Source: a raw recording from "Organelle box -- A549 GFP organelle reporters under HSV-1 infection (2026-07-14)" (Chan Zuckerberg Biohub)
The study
Live A549 human lung adenocarcinoma cells, each well carrying one GFP-tagged organelle marker, are left uninfected or given mCherry-tagged herpes simplex virus 1 (HSV-1) at MOI 3 and imaged every 3 h on a spinning-disk confocal.

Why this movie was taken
It is one of 32 infected fields (wells C2, D2) for this marker, with 18 uninfected control fields (A2, B2), collected to follow organelles during infection. It was not chosen for what it shows and may be uneventful. This is infected well D2. Top left: GFP, archived as EDC4 (P-bodies), but the name is doubtful: the pattern matches ATG101 (autophagosome formation sites) on other plates, so lines may have been swapped. Top right: label-free phase. Bottom left: viral mCherry, which fills infected cells. Bottom right: Hoechst (DNA). GFP is a maximum projection that may not span the cells' depth; the others are one plane. Six frames, 0 to 15 h after virus addition; 0.351 µm per pixel. Fixed contrast, gamma 0.7; bright parts can saturate. No bleaching, drift or focus correction. Cells can move, divide or detach unseen between frames.

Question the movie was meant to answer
Do the GFP pattern, cell shape, nuclear DNA and viral mCherry signal change over the 15 h after virus addition, and if so when and in which cells?

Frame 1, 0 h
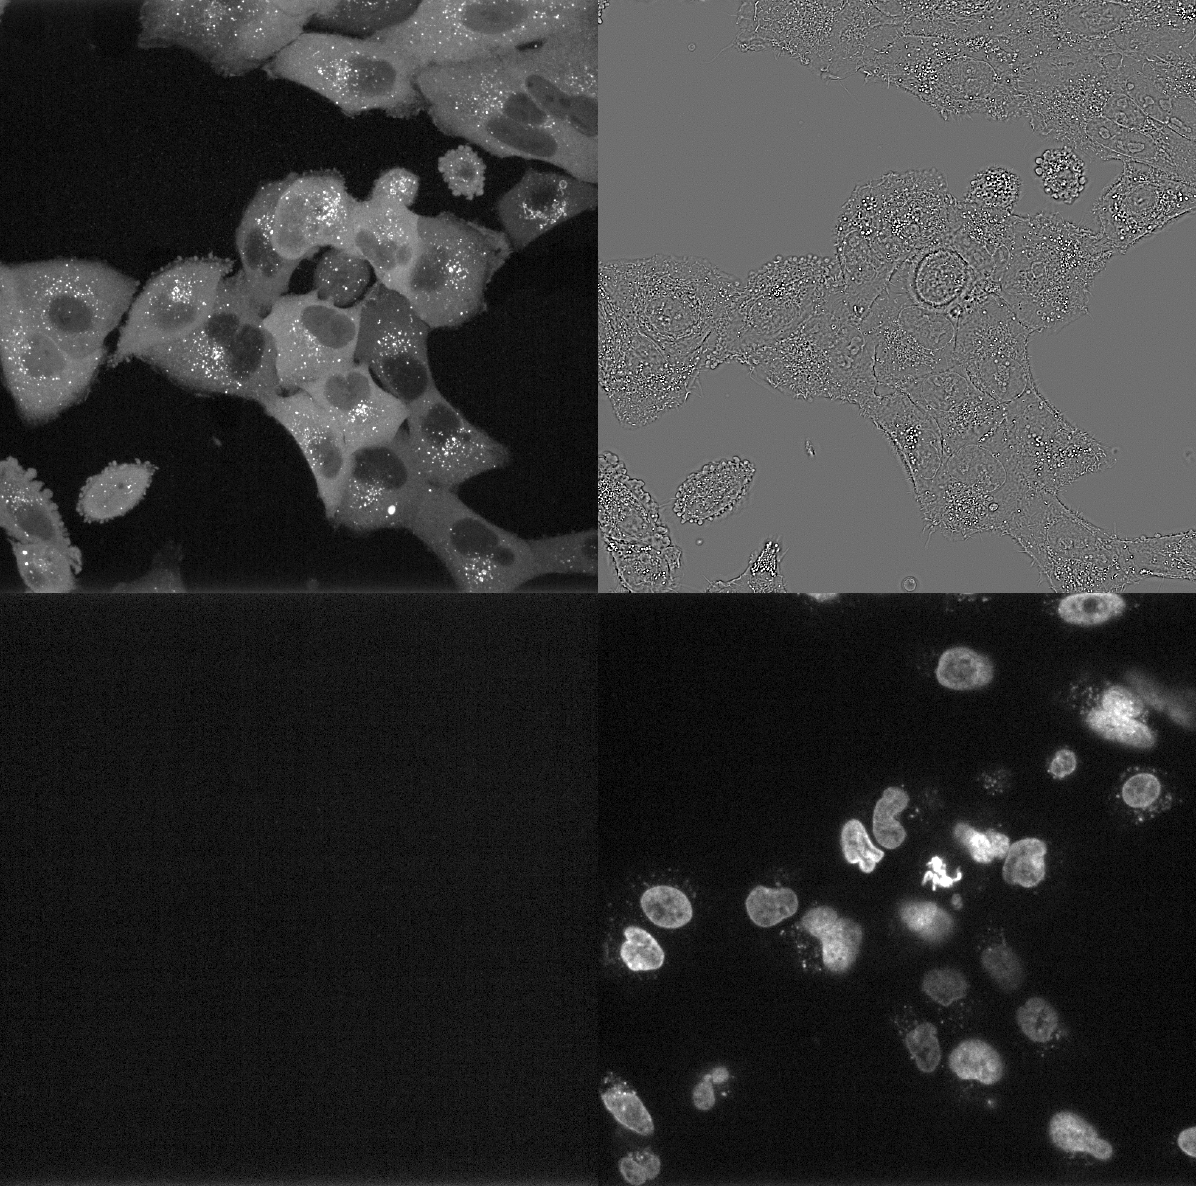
These A549 cells, an epithelial line from a lung adenocarcinoma, are at the starting point of infection. They are spread in cohesive islands with open substrate between them, and no cell shows mCherry above background. That fits virus that has just been added: HSV-1 must fuse with the cell, send its capsid to a nuclear pore and release its DNA before viral genes are expressed. At MOI 3, about 95% of cells should receive virus if the titre holds for this line.

The GFP-tagged protein is spread through the cytoplasm, mostly excluded from nuclei, and concentrated in many puncta, often clustered beside the nucleus. If it is EDC4, these are mRNA-decapping bodies; if ATG101, they are probably autophagosome initiation sites. Either could respond, since HSV-1 is known to degrade mRNA through vhs and restrain autophagy through ICP34.5. Puncta number varies between cells even before infection takes hold.

Most nuclei are in interphase with textured chromatin, several of them lobed. One rounded cell within the central island has condensed chromosomes and is in mitosis, so the population is cycling. A few small, knobbly cells with compact or fragmented-looking nuclei are probably stressed or dying already; this early, they should not be blamed on the virus.

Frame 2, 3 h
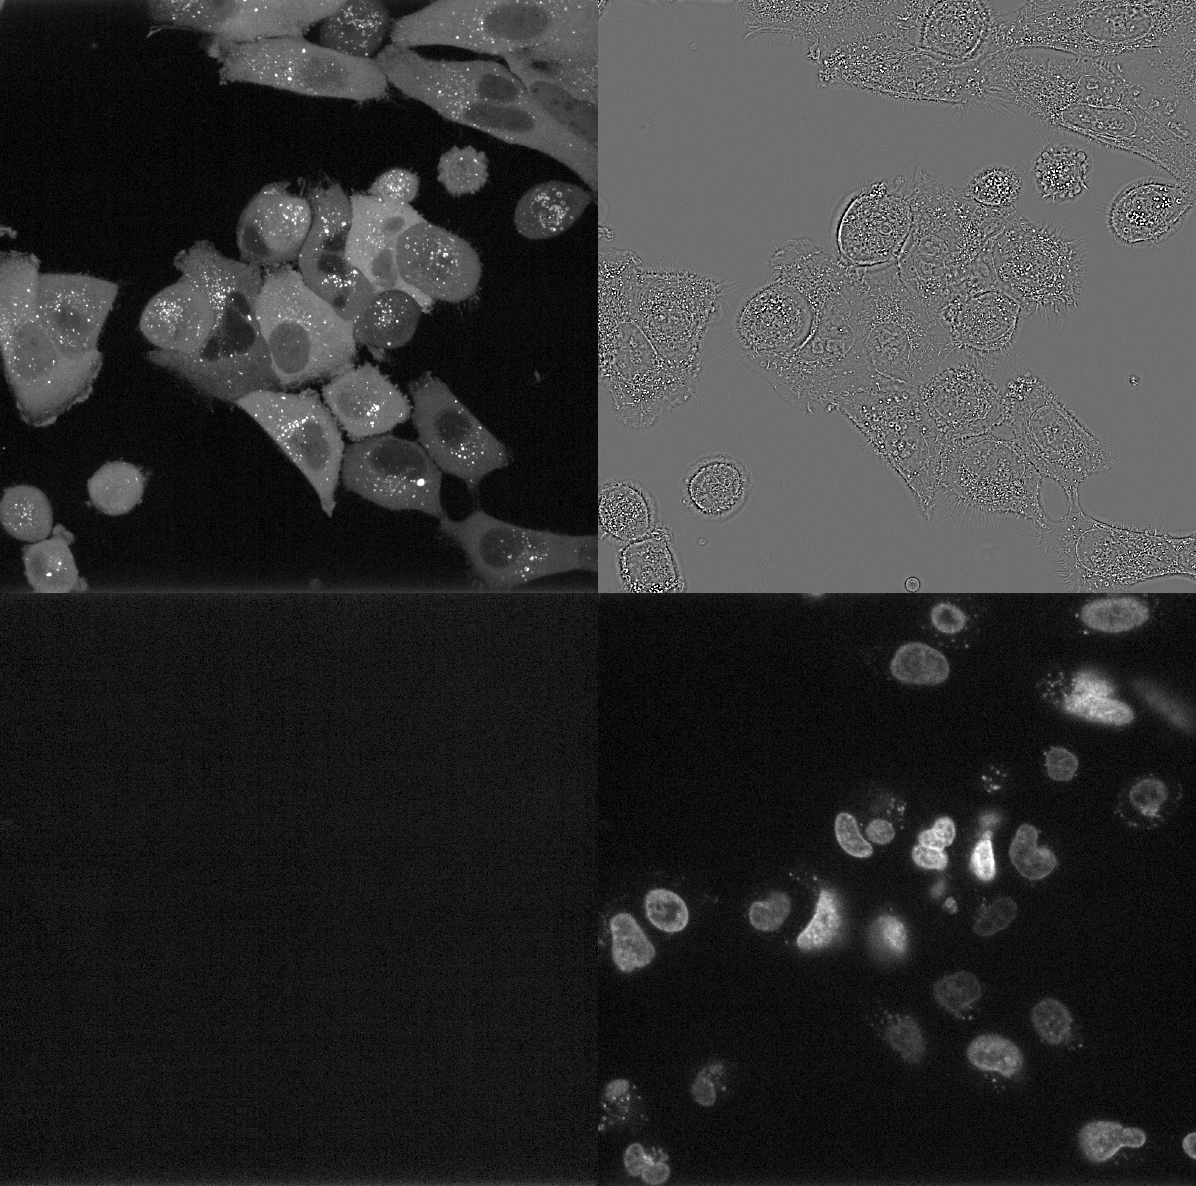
The cells are losing their spread shape before any viral mCherry is detectable. Several members of the central island, the neighbour to its upper right and the lower-left group have rounded or contracted, and the area covered by cells has fallen by about 13%. Gaps have opened within the island, and fine retraction fibres mark withdrawing edges. The rounded cells contain uncondensed nuclei, so this is not mitotic rounding. Over the same 3 h, cells in three uninfected fields spread further instead, so ordinary culture or imaging stress is unlikely. An early viral effect on adhesion or the cytoskeleton is the more likely cause; in fibroblasts, virion-delivered vhs is already degrading host mRNA at 2 h, and vhs lowers transcription of many integrin-adhesion genes by 8 h (PMC7925104). Something else in the inoculum remains possible, because how the control wells were treated is not stated. The missing mCherry does not rule out infection, since the reporter may not yet have accumulated.

GFP puncta persist in most cells but are on average about a fifth fainter, and few remain in the isolated lower-left cell. Their tighter grouping in rounded cells probably reflects cytoplasm drawn in around the nucleus, not new assembly.

The mitotic cell has apparently left mitosis: its condensed chromosomes are gone, and a flattened, similarly GFP-dim cell beside its former position has a bright, multilobed nucleus or several nuclei. Faulty division is possible, but the division itself was not captured.

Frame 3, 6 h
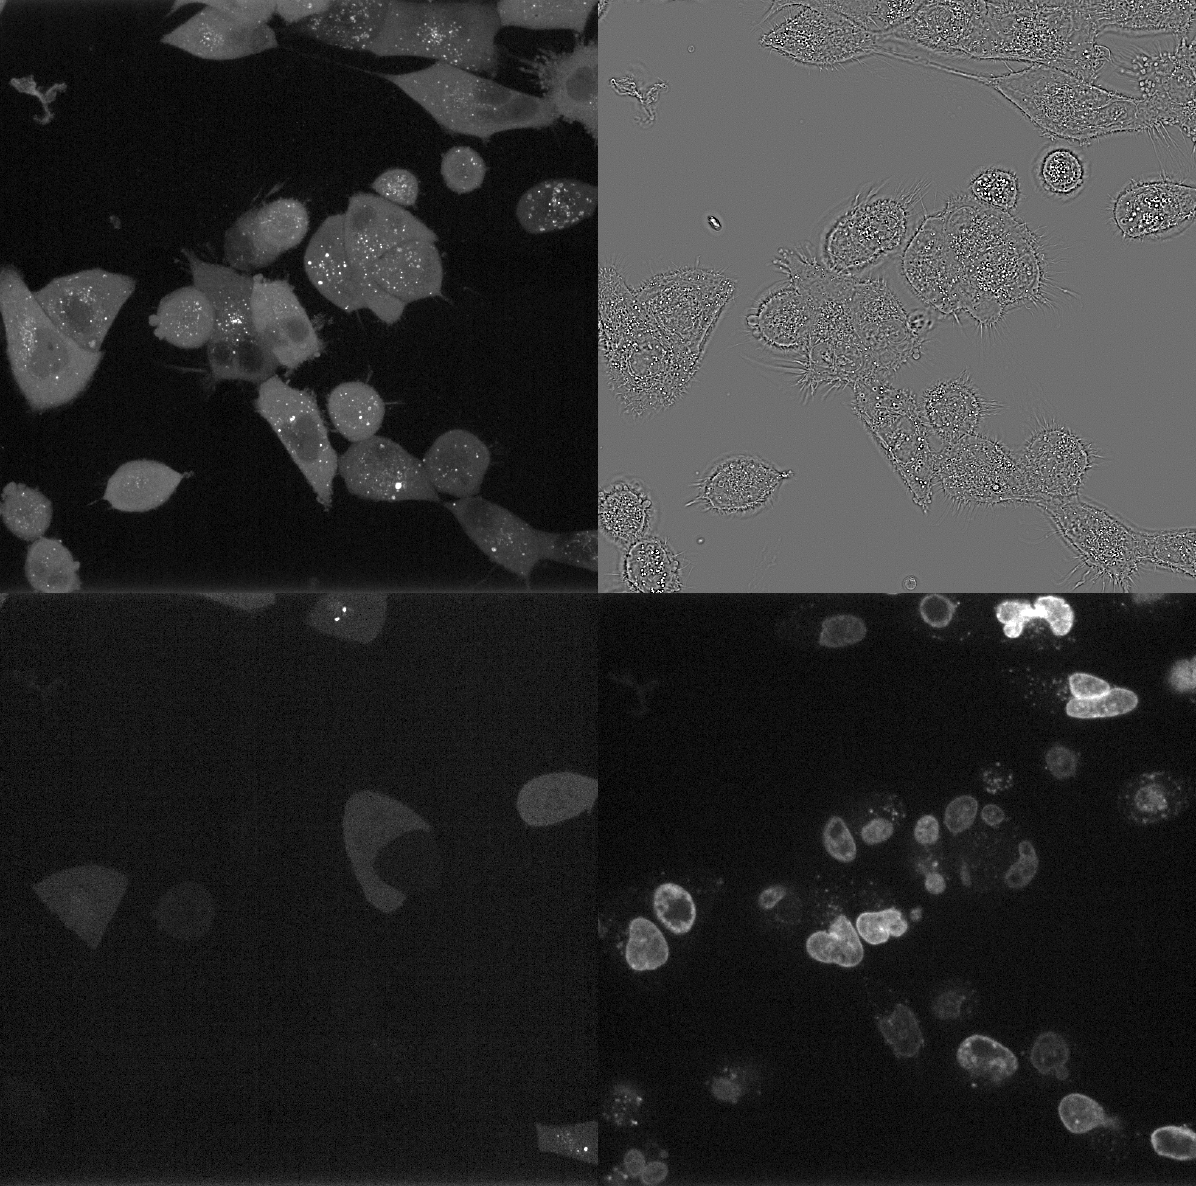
Viral gene expression has become detectable, though only in a minority of cells. mCherry is weak but clear in one cell of the left-hand pair, the isolated oval cell, a crescent-shaped cell wrapped around a much dimmer neighbour, and cells at the top and lower-right edges. It is just above background in that wrapped neighbour and in the round cell left of the central cluster. Given the planned MOI, the dark cells may be slower rather than uninfected.

Chromatin is clearing from the interior of several nuclei and collecting at their rims, notably in the mCherry-positive cell of the pair. This fits viral replication compartments displacing host DNA. Similar clearing in a lower-island cell with only a few faint mCherry specks suggests that the reporter can lag. Bright mCherry spots overlap two cleared nuclei; they could be viral assembly foci if the tag is on a virion protein.

The island has broken into clusters, and the area covered by cells is now about a third below its starting value, whereas uninfected cells kept spreading. Within the field, shape does not track mCherry: the paired positive cell stays spread, some negative cells round further, and the isolated lower-left cell has partly re-spread. Contraction may therefore reflect infection steps that precede the reporter, or a response shared by the whole well. GFP puncta persist in several positive cells, so early expression does not abolish them, but they have faded to about half their starting brightness in positive and dark cells alike, a fade not seen without virus.

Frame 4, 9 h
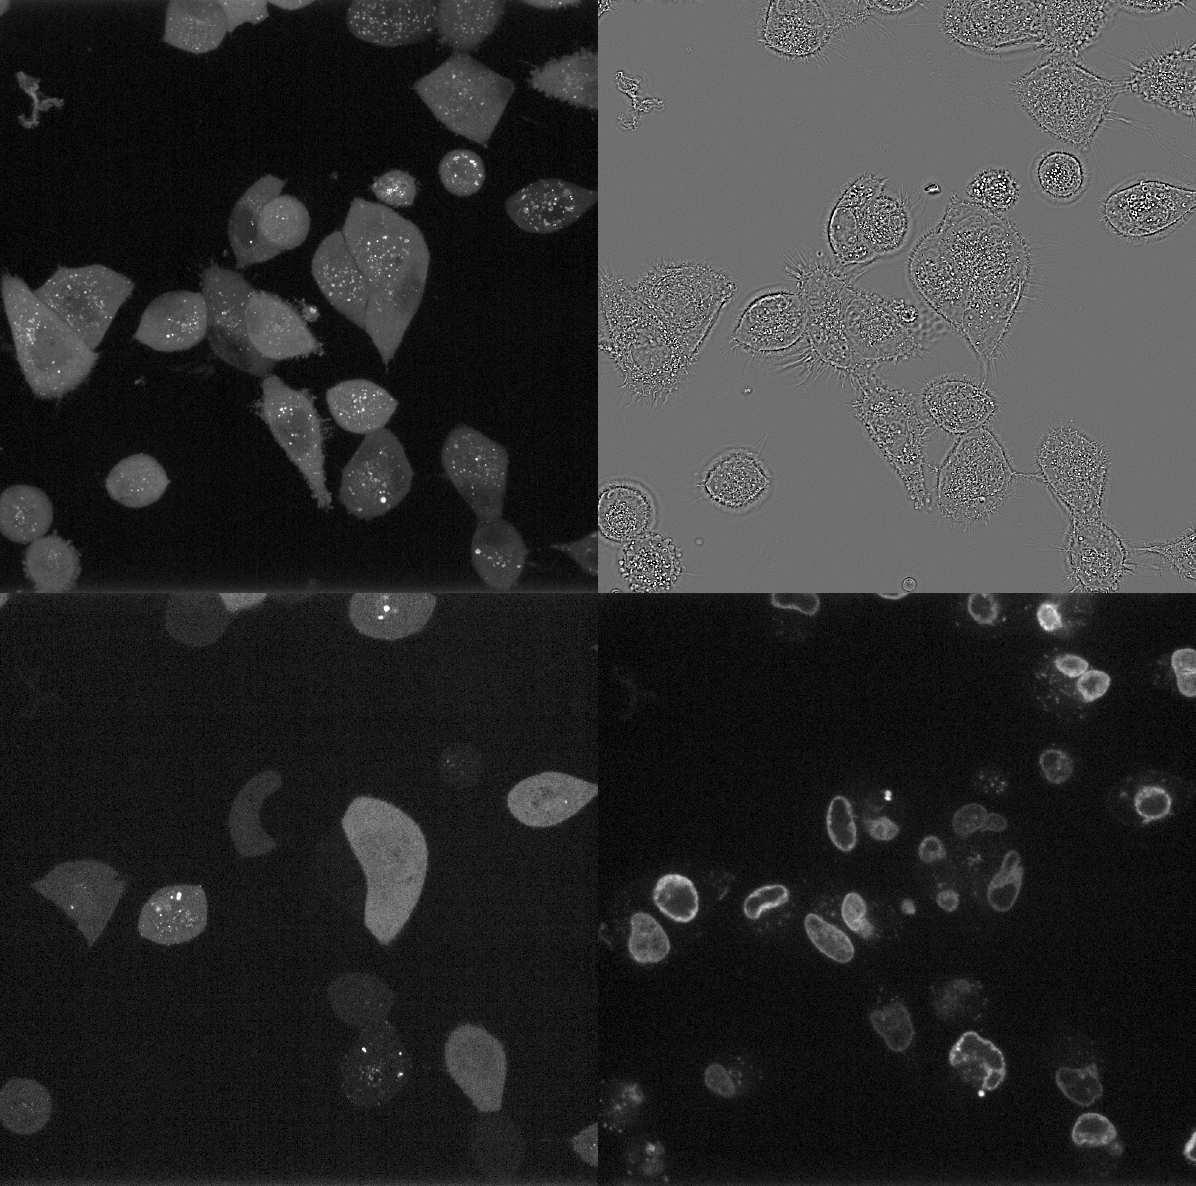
Two neighbouring infected cells have apparently fused. At 6 h a sharp mCherry step separated the crescent-shaped cell, about 620 µm², from the much dimmer cell it wrapped, about 400 µm². That border has now gone from both mCherry and GFP, and one evenly filled cell of about 1,000 µm² holds the nuclei of both. HSV-1 glycoproteins that drive entry can also fuse infected cells, so this is probably viral, although the merging itself fell between frames. A third cell stays separate along its border and is only faintly positive.

Viral gene expression is also strengthening cell by cell. mCherry has risen in the fused cell, the isolated oval cell and the cell left of the central cluster, and newly appears in others, including the small crescent-shaped cell and several lower-island cells. A sizeable group is still dark, so cells are out of step; differing virus dose or cell state could explain this.

Host chromatin is now drawn into rims around cleared interiors in many positive cells, as expected if replication compartments are expanding, while the dark partner in the left-hand pair keeps textured chromatin. The lower-island cell that cleared early is now weakly positive, supporting reporter lag.

The top-edge cell keeps its bright mCherry foci over the nucleus. The cell left of the central cluster has gained large foci overlapping its nucleus plus smaller ones elsewhere, perhaps virion assembly or tagged protein in vesicles. It re-spread as mCherry rose, so rounding is reversible and a poor guide to infection in a single cell. GFP puncta persist without general brightening; their earlier fading has slowed.

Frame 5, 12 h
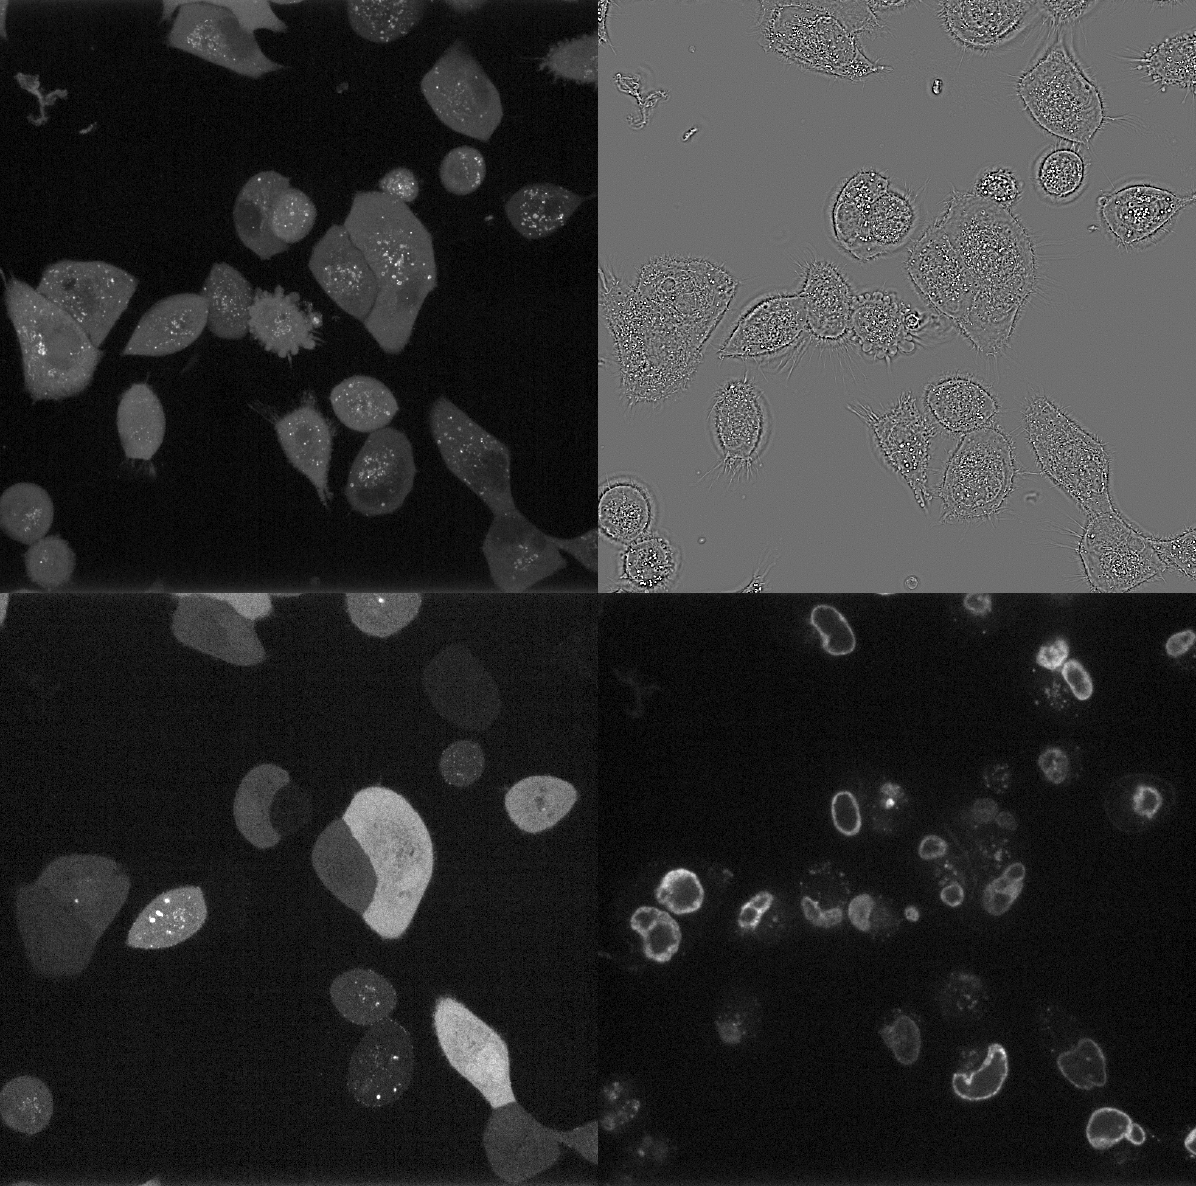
Viral gene expression is still rising and has now reached cells that lagged. mCherry has strengthened in the large fused cell and the spindle-shaped cell at the lower right, and the fused cell's separate neighbour, barely positive at 9 h, is now clearly so. It newly appears in the lower partner of the left-hand pair, becomes clear in a spread cell at the upper right, and is faint in the cell nestled in the small crescent. The isolated oval cell and the pair's upper cell have instead stopped rising, so some early starters may already be near their plateau. The pair's lower partner lost its textured chromatin over the same interval, and its nucleus now has rimmed, cleared compartments.

Several late cells touch earlier positives, so progeny virus could be spreading between neighbours; slow primary infection would look the same. A sharp mCherry step still separates the fused cell from its neighbour, and another divides the left-hand pair, so fusion has not reached every contact between infected cells.

Foci persist in the cell left of the central cluster and become clearer in the lower-island pair, so tagged protein probably accumulates locally in some cells. In the central cluster, a cell without detectable mCherry has contracted into a spiky ball, so shape still does not track the reporter. GFP puncta persist in most positive cells but have dimmed in the small round one.

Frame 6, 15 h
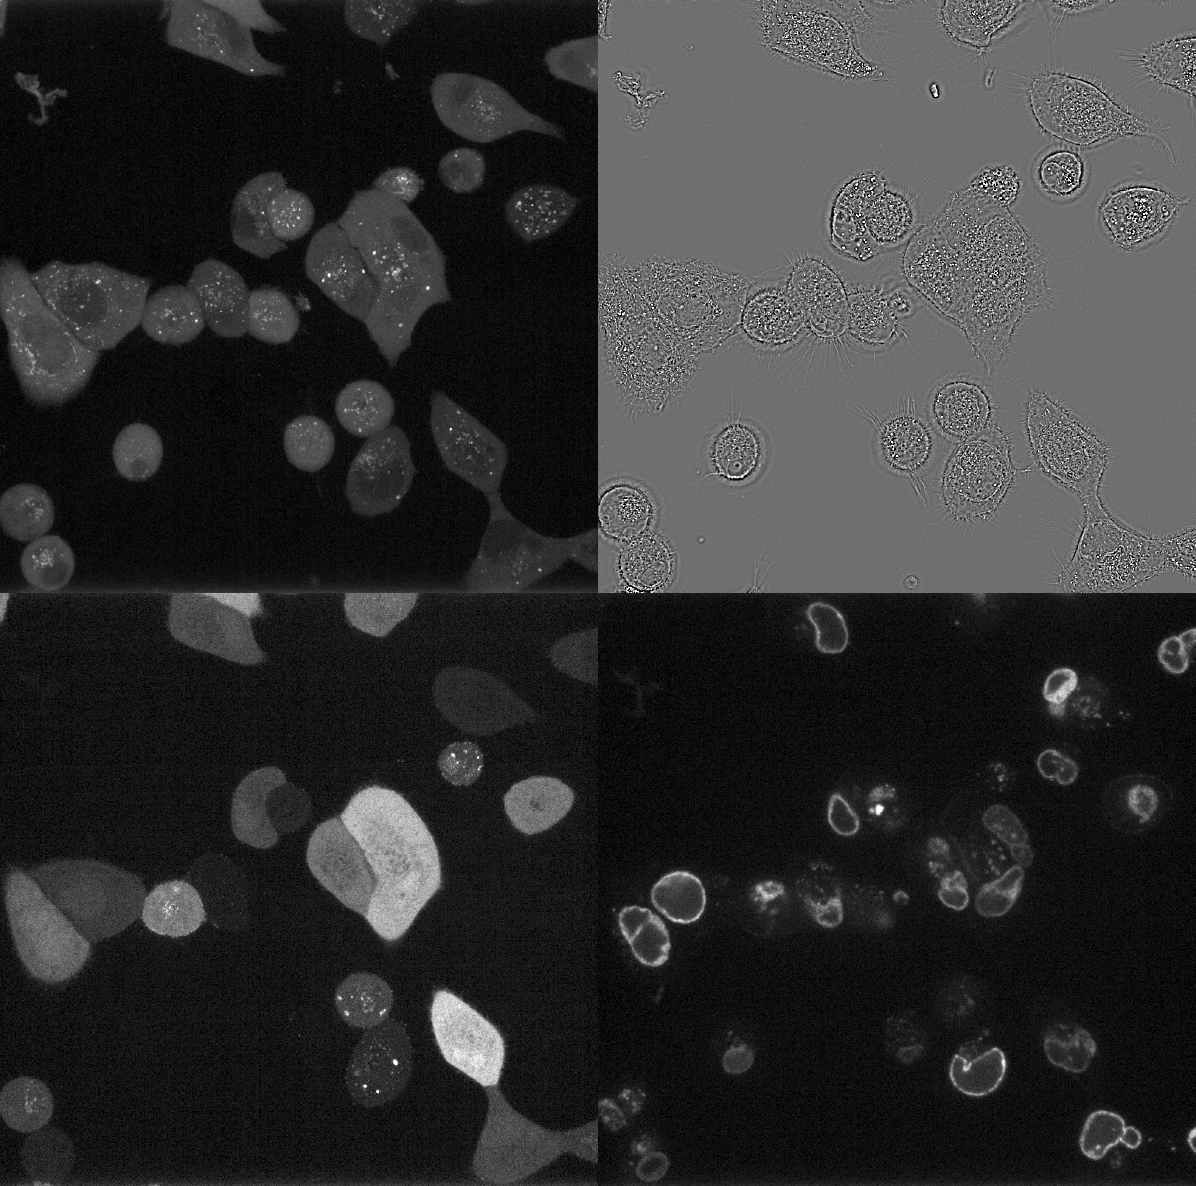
Viral expression is still accelerating in late-starting cells while several early starters have levelled off. The lower partner of the left-hand pair, newly positive at 12 h, now has about twice the mCherry of its earlier partner, which has barely changed since 9 h. The fused cell's neighbour has more than doubled, whereas the isolated oval cell is flat. Late onset therefore need not mean weak infection. Faint mCherry newly marks the lower cell of the lower-left pair and the middle cell of the central cluster, and a cell at the upper-right edge has become clearly positive.

In the pair's upper cell, the chromatin rim now encloses one smooth, enlarged interior, probably because replication compartments have merged. Its partner's compartments remain divided.

The cell left of the central cluster has rounded again, swapping its large foci for a central cluster and a speckled periphery. Tagged particles may be moving outward, though rounding also shifts the sampled plane. Foci increase in the small round cell. Three cells without clear mCherry also became smooth and round, so stress or reporter-silent infection remains possible. GFP puncta persist in most positive cells, but on average they are less than half as bright as at the start, in positive and dark cells alike. Uninfected fields kept most of their punctum brightness over 15 h, so bleaching alone does not explain the loss.

